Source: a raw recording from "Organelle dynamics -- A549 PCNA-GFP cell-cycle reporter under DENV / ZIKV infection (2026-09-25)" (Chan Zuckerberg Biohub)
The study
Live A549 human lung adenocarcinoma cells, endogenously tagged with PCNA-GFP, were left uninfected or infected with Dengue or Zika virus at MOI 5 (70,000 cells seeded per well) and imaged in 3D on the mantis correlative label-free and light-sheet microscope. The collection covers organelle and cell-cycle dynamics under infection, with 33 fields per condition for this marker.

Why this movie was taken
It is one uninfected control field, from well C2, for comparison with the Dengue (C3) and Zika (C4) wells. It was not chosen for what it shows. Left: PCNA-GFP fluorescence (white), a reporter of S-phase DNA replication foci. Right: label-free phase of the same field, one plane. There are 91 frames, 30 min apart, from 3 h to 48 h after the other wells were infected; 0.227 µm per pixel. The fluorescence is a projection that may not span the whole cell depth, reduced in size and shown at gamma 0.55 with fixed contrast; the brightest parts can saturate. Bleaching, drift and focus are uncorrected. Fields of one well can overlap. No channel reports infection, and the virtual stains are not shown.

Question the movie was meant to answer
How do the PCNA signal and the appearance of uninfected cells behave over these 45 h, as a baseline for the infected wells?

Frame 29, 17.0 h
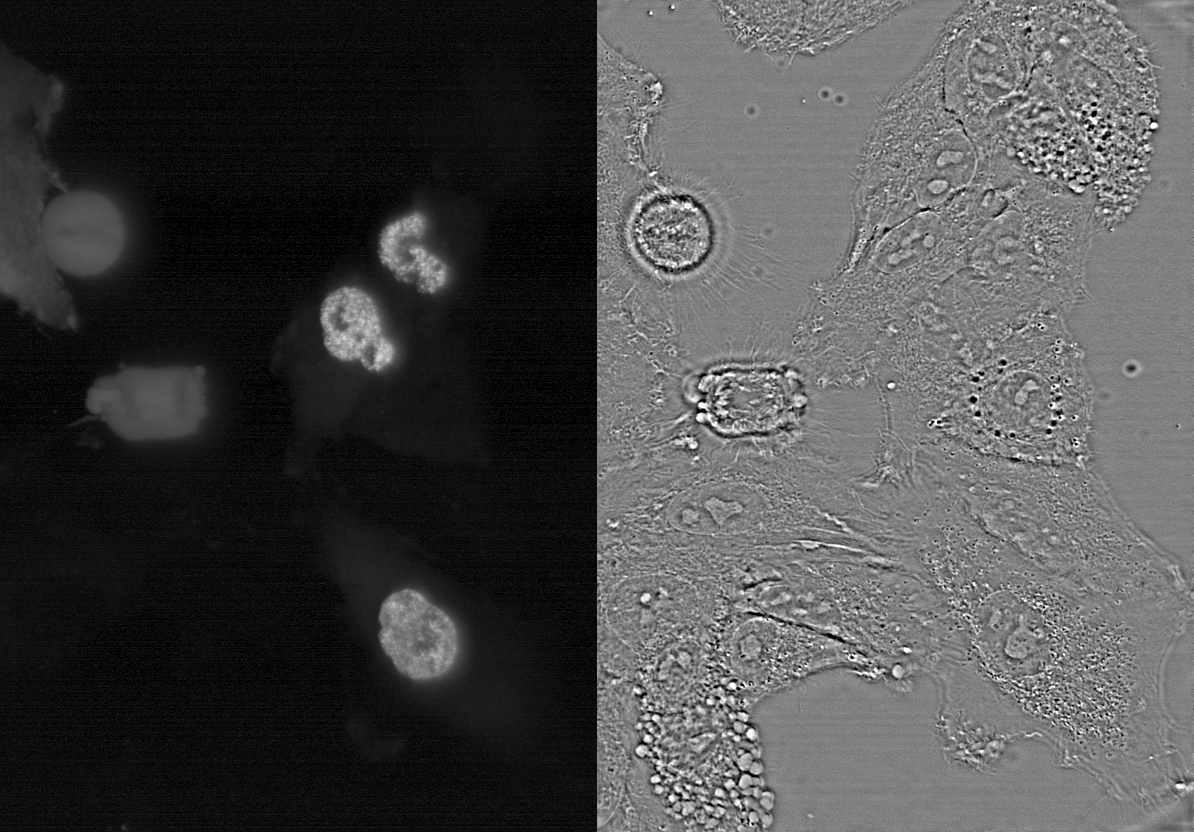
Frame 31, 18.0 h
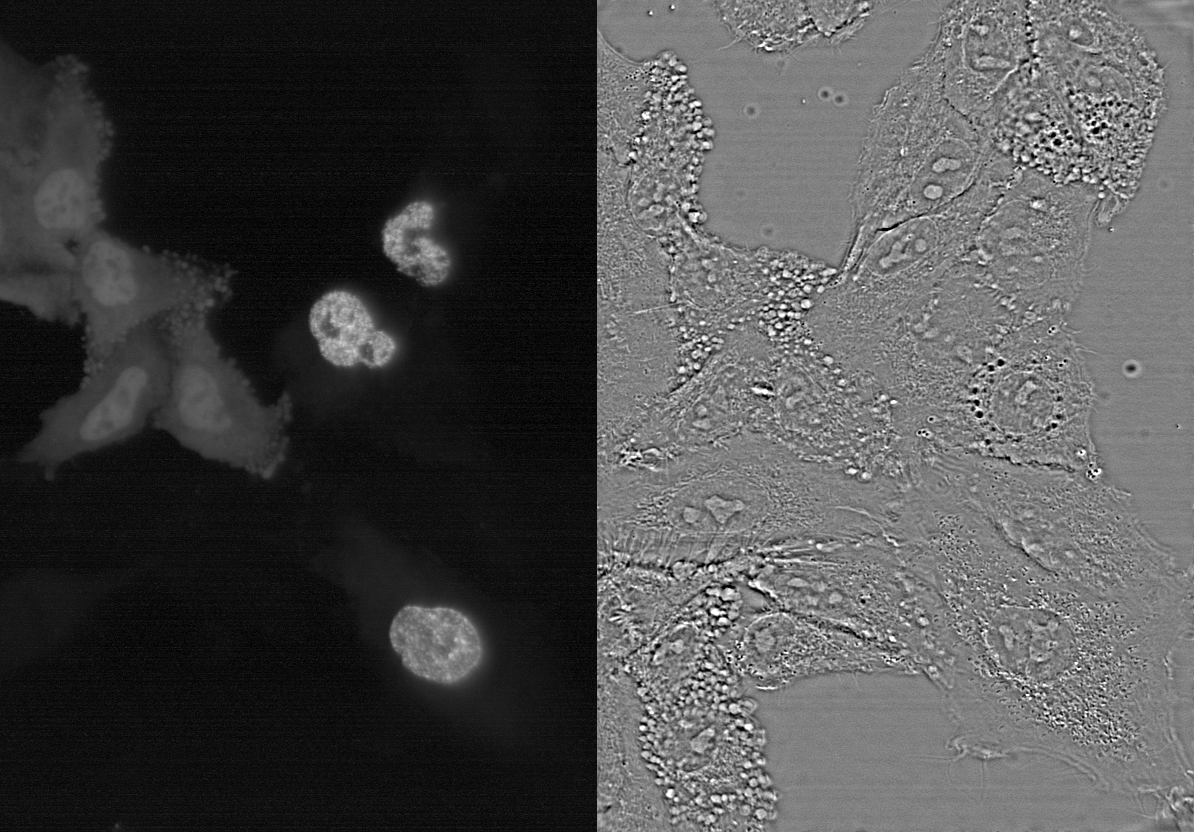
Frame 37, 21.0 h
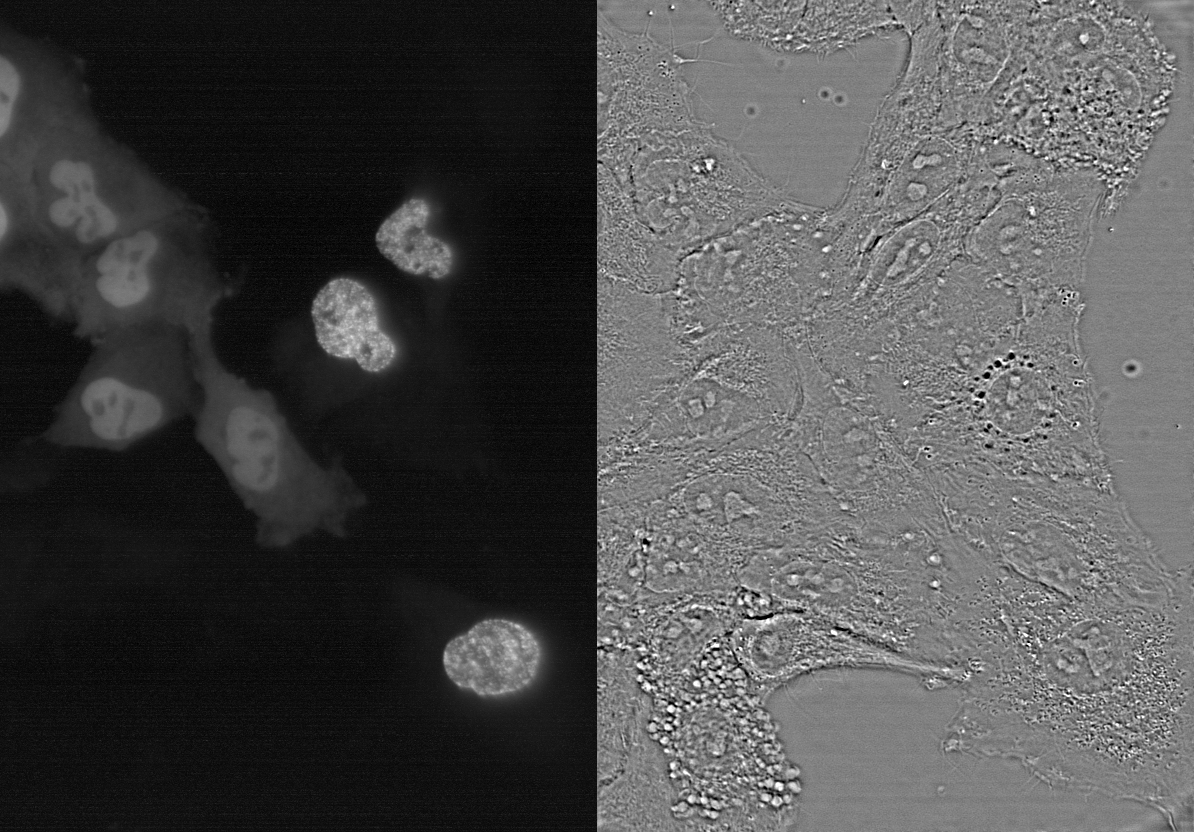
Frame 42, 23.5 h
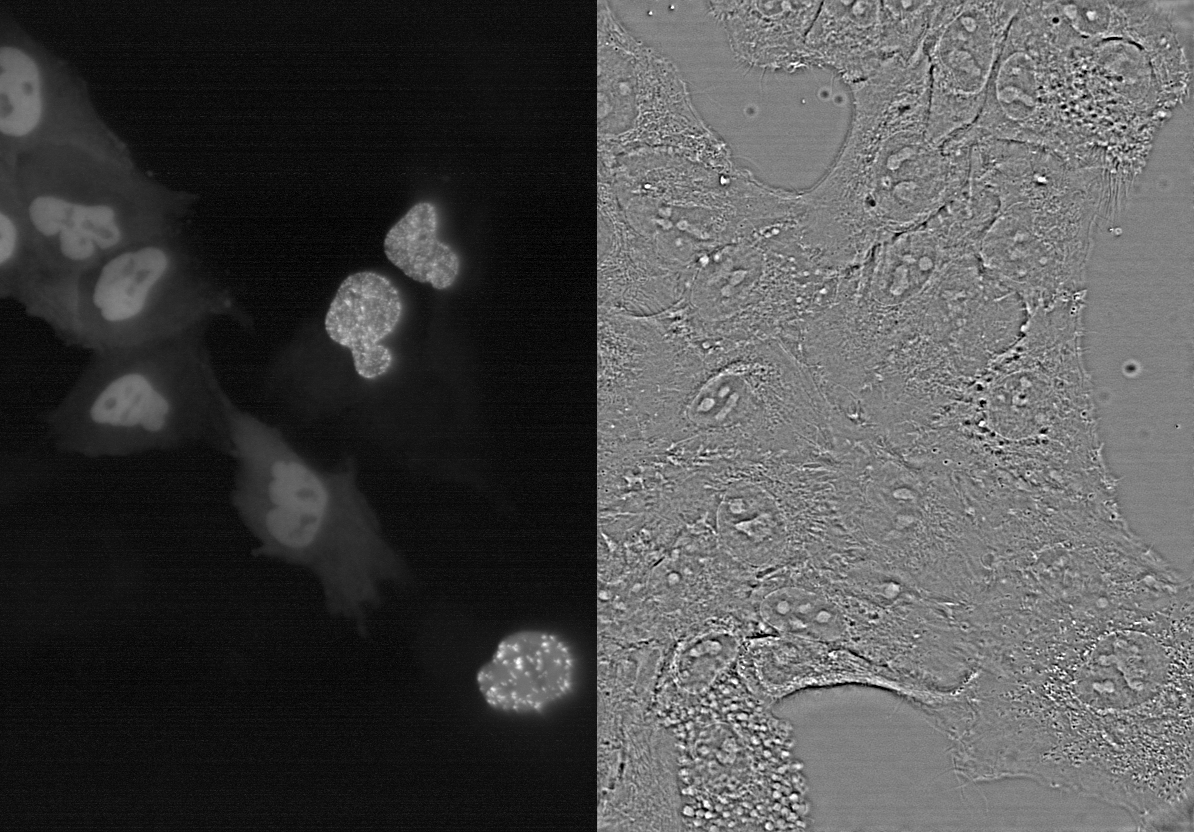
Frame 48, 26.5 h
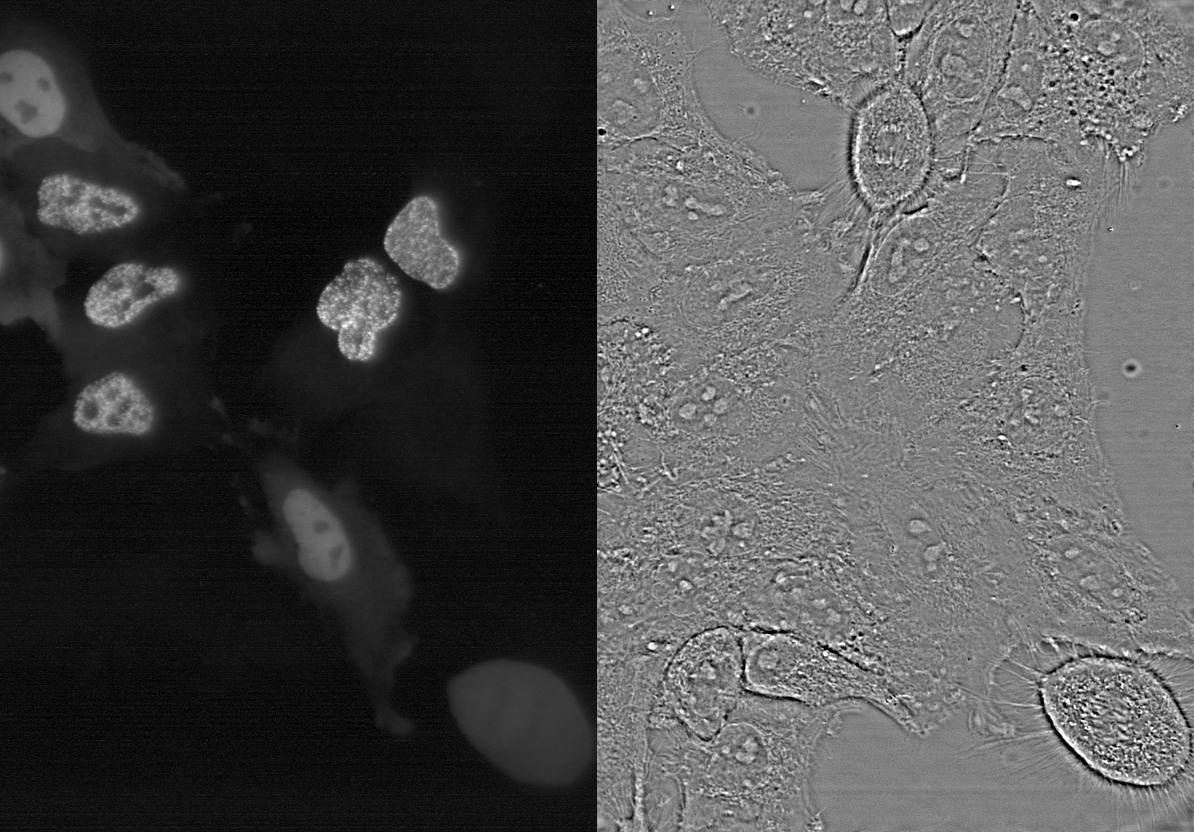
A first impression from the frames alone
Probable sisters with discordant G1: the migrating cell enters S about 5.5 h after the one that stays in the group. Seen: the anaphase cell gives two daughters by 17.5 h. The one that stays beside its relatives has S foci by about 25.0 h. The one that polarises and crawls away stays diffuse until about 30.5 h. Other sister pairs start S within 0.5-2 h of each other. Inference: the tracking makes these two sisters, so the roughly 7 h versus 13 h of G1 is not explained by the mother alone. Isolation, migration or unequal inheritance of a G1 inhibitor could each cause it. The notes compared the migrant with 'relatives' and did not point out that one is probably its sister. In the same frames the migrant keeps more cytoplasmic PCNA.

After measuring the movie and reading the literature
Sister cells start DNA copying hours apart
Two uninfected sister lung cancer cells began copying their DNA about five hours apart; similar or larger mismatches occurred in 4 of 11 timed sister pairs and are already described in print, and whether crawling away has anything to do with it is untested.

When a cell divides, its daughters often begin the next DNA replication at similar times. The first reader proposed that in this uninfected A549 field a daughter that crawls off starts about 5.5 h after the one that stays.

What cannot be tested here comes first: the cause. The movies carry no reporter of p21, CDK2 or DNA damage, nothing perturbs movement or contact, and all control fields come from one well.

The observation itself is real, for this one pair. At 17.0 h one cell is in anaphase with a left-right axis while a metaphase cell lies well above; half an hour later two daughters sit on that axis. The stay-at-home sister shows replication foci at 25.0 h, the crawler at 30-30.5 h. The crawler's end of S and its mitosis are late by about the same amount, so neither dimness nor an incomplete projection explains the gap. From birth it moved 5.1 against 2.4 um/h.

The case is not unusual. In five control fields, 4 of 11 timed pairs differ by more than 5 h, and this is the least extreme: in the others one sister had still not entered S at least 7, 13 and 13.5 h after its sister. The other seven agree within 2.5 h. Further pairs never entered S before the end.

Is crawling linked to the delay? The evidence is mixed. Against my ordinary reading, the late sister has the higher early path speed in 4 of 4 discordant pairs, and delay tends to rise with speed difference (Spearman 0.62, p=0.056; discordant against concordant, p=0.038; post hoc). On the other side, the late sister is faster in only 6 of 10 pairs and ends farther away in only 3; the trend weakens with net displacement (p=0.16) or without the pair whose path is least reliable (p=0.13). In other4 the late cell leaves only after about 13 h in G1; in other5 neither late cell goes far. The "isolated" cell has PCNA-dim neighbours in phase and touched its relatives to about 23.5-24.5 h. Its nuclear PCNA lagged its sister's before that, but total nuclear signal was equal by 24 h, so this does not settle when the sisters diverged.

The record reports no such analysis. The nearest paper, PMC8703172, describes daughters of one mitosis making decisions 1-15 h apart, and over 20 h in PC3 cancer cells; PMC5464964 shows sisters with unequal G1 using endogenous PCNA; PMC5364389 links one-sided DNA damage to long G1. Only a small, untested motility bias is left as new. For this archive, the practical point is that these control fields already contain discordant and non-cycling daughters.

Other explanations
1) Migration or loss of contact is linked to late S (about 15%). For (against my reading): B2 moves twice as fast from birth; the late sister has the higher first-7-h path speed in 4 of 4 discordant pairs; over 10 pairs delay against speed difference gives Spearman 0.62, p=0.056, and discordant v concordant pairs differ, Mann-Whitney p=0.038 (post hoc). Against: the late sister is faster in only 6 of 10 pairs (sign p=0.75) and has the larger net displacement in 3 of 10 with one tie; with net displacement Spearman 0.48, p=0.16; without C, whose path is waypoint-inflated, 0.54, p=0.13; without B (net) 0.43, p=0.25. In C the late sister stays (net 5 v 7 um); in D speeds are near equal (2.8 v 2.6 um/h); in F the late cell parts from its sister only at about frames 57-63, just before the sister's S entry and after about 13 h in G1. B2 is alone only among bright cells: phase shows PCNA-dim cells around it, and it touches its relatives to about frames 42-44.
2) Reverse order: long G1 gives time to crawl off. Fits F; does not fit B2, which moves from birth. Not separable overall.
3) Unequal inheritance of an inhibitor or damage: one mechanism within the best explanation, untested.
4) Wrong lineage (about 3%): contradicted by the anaphase axis. 
5) Detection failure in a dimmer or partly projected nucleus (about 2%): the index is normalised and S end and mitosis are late too.
Not decisive: the crawler born at 7.0 h entered S after about 4 h and travelled about 100 um, but moved fastest (12 um/h) after S entry.

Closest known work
Nearest: PMC8703172 (opened passages): asynchronous proliferation-quiescence decisions of the two daughters of one mitosis, 20-40% of 3T3 cells entering G0, 1-15 h apart; PC3 cancer cells often a few hours, up to over 20 h. Same phenomenon and range; differs in G0 reporter and cell line.
PMC5464964 (opened passages): endogenous mRuby-PCNA reporter; 68% of sister cells developed distinct cyclin D1 kinetics and so differed in G1 length, with almost identical starting levels. Same readout; differs in cell line; no link to migration in the passages read.
PMC5364389 (opened passages): hTert-RPE1; sister G1 lengths correlate at R=0.53; only one sister has a 53BP1 focus in 29% of mitoses, and G1 cells with a focus have longer G1. A mechanism not testable here.
PMC6039982 (opened passages): A549 pedigrees under a toxin; sister correlations, not G1 timing.
PMC7927118, PMC9258891 (not opened; search hits): tracking tools for FUCCI and motility.
Left as new: only an untested within-pair link between early speed and late S in A549; I found no paper testing it, in a limited search.

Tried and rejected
The first tracker lost B2 and gave shaky areas; replaced by waypoint-guided measurement. The automatic tracker lost B2 and D2, put C2 onto C1 (false onset 65) and gave false onsets for B2 (44), D2 (85) and other4 G1 (34); these were replaced by the images and a check. Its R tracks began with a jump, so R1/R2 G1 is taken from images (S at frames 26, 27). Speeds of concordant pairs come from this tracker and are approximate; pair E is left out of a check as a near tie. A check was run after seeing the pairs, uncorrected, with censored delays as lower bounds. The reader's statement that other pairs agree within 0.5-2 h holds for the timed pairs of the main movie (A, R) but fails in other4 and other5. An early lag in nuclear PCNA as a sign of commitment was considered, but the integrated signal is equal again by frames 43-44, so it is not relied on.

